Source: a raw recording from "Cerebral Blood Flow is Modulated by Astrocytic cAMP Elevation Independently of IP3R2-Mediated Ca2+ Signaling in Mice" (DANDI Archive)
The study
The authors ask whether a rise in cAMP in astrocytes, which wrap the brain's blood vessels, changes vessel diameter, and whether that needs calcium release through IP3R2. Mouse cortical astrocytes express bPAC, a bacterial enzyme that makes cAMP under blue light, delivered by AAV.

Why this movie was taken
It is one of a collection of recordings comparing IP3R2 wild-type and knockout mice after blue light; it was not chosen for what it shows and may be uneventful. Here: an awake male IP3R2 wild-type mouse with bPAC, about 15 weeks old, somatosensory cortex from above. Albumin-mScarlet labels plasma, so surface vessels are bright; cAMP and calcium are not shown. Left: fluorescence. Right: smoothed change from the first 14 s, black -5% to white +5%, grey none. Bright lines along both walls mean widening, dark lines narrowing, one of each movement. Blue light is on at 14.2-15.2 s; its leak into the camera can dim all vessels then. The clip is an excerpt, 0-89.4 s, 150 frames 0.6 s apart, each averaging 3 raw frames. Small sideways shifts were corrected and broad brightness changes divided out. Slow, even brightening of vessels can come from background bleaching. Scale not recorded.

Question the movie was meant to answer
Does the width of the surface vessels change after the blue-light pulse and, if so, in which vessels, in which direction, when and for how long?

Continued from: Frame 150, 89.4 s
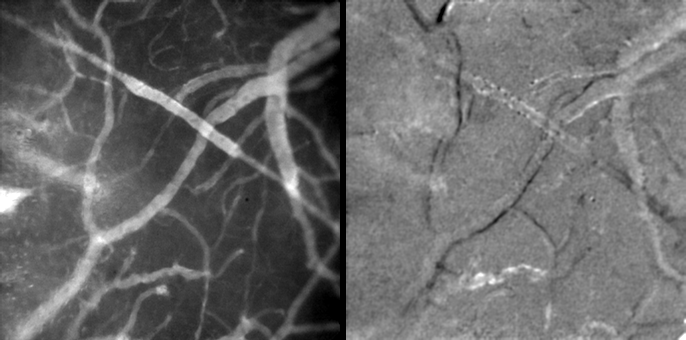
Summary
Pial arteries distribute blood across the cortex, and their smooth-muscle tone, together with blood pressure, sets lumen width; veins drain it. Astrocytes could modify that tone through cAMP and IP3R2-dependent calcium, but neither messenger is visible here. The presumed arteries were never still. Before light they were slightly wide at 0.0 s, dilated by 12-17% at 5.4-7.8 s and by a few per cent at 11.4 s. After the pulse at 14.2-15.2 s they stayed quiet until 29 s, then widened at 30.0 s (5-13%), 33.6-39 s (peak 35.4 s, 21-26%), 45.6-47.4 s (10-16%), 55.2-64 s (peak 59.4 s, 23-28%, with a second surge at 62.4 s) and 70.2-71.4 s (7-14%). Between dilations they returned to about the same narrow level as before the light. The thin side branch and its twigs led the larger arteries by about 0.3-0.6 s in most dilations, which fits relaxation spreading upstream better than a pressure pulse. Veins changed less and more slowly: the trunk's lower continuation narrowed by 5-6% around 32-34 s, before the first large dilation, and the short branch crossing the thin artery, probably a small vein, widened in two steps to 8% and then 11% and stayed about 8% wide.

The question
Partly answered. Width changed after the light in the curved and winding arteries, the thin side branch and the presumed arteries beyond the trunk. The arteries showed no clear change for about 14 s; two dilations of about 6 and 9 s then peaked roughly 20 and 44 s after the pulse, at about twice the largest pre-light size. No sustained arterial dilation or constriction appeared. Only the short branch stayed wider. The cause is open: 14 s of baseline and one pulse cannot exclude chance, and running dilates pial arteries by about 20% in other awake mice (PMC4181491). In a second recording of this mouse a large artery dilated by 10-15% at 28.8 s and by 13% at 85.8 s; in one knockout the arteries dilated by 11-16% at 16.2 s, right after the pulse. Timing therefore varies, and an astrocyte cAMP effect on the size of the dilations is possible but unproven.

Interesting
1. The thin side branch and twigs opened before the curved artery (4.8, 29.4, 45.0, 54.6 s), and the branch closed before it (40.2, 47.4, 61.2, 72.0 s). Dilation may start in small arterioles and be conducted upstream, as in evoked dilation (PMC7481125). Sure of the order, less of the cause. Test: fast two-photon diameter traces with smooth-muscle and endothelial calcium imaging.

2. The straight vessel's far stretch narrowed by 5-10% for one or two frames at a time (8.4, 13.2, 23.4-24.0, 42.0, 66.0 s) while its thicker stretch brightened, and it widened during the large arterial dilations. It may be a dural vessel; most of these constrict during running (PMC4181491). The changes are clear, but the identity is a guess. Test: depth-resolved imaging with treadmill or video tracking.

3. The trunk's lower continuation narrowed just before the first large dilation, and the short branch widened after both large ones. Running lowers blood in large draining veins before inflow rises (PMC11931294), so movement may link them. Moderately sure of the widths. The trunk's dimming at other dilations is weaker evidence, since its width often did not follow and dividing out broad brightness can darken tissue beside bright arteries. Test: arterial and venous diameters with movement and intracranial pressure.

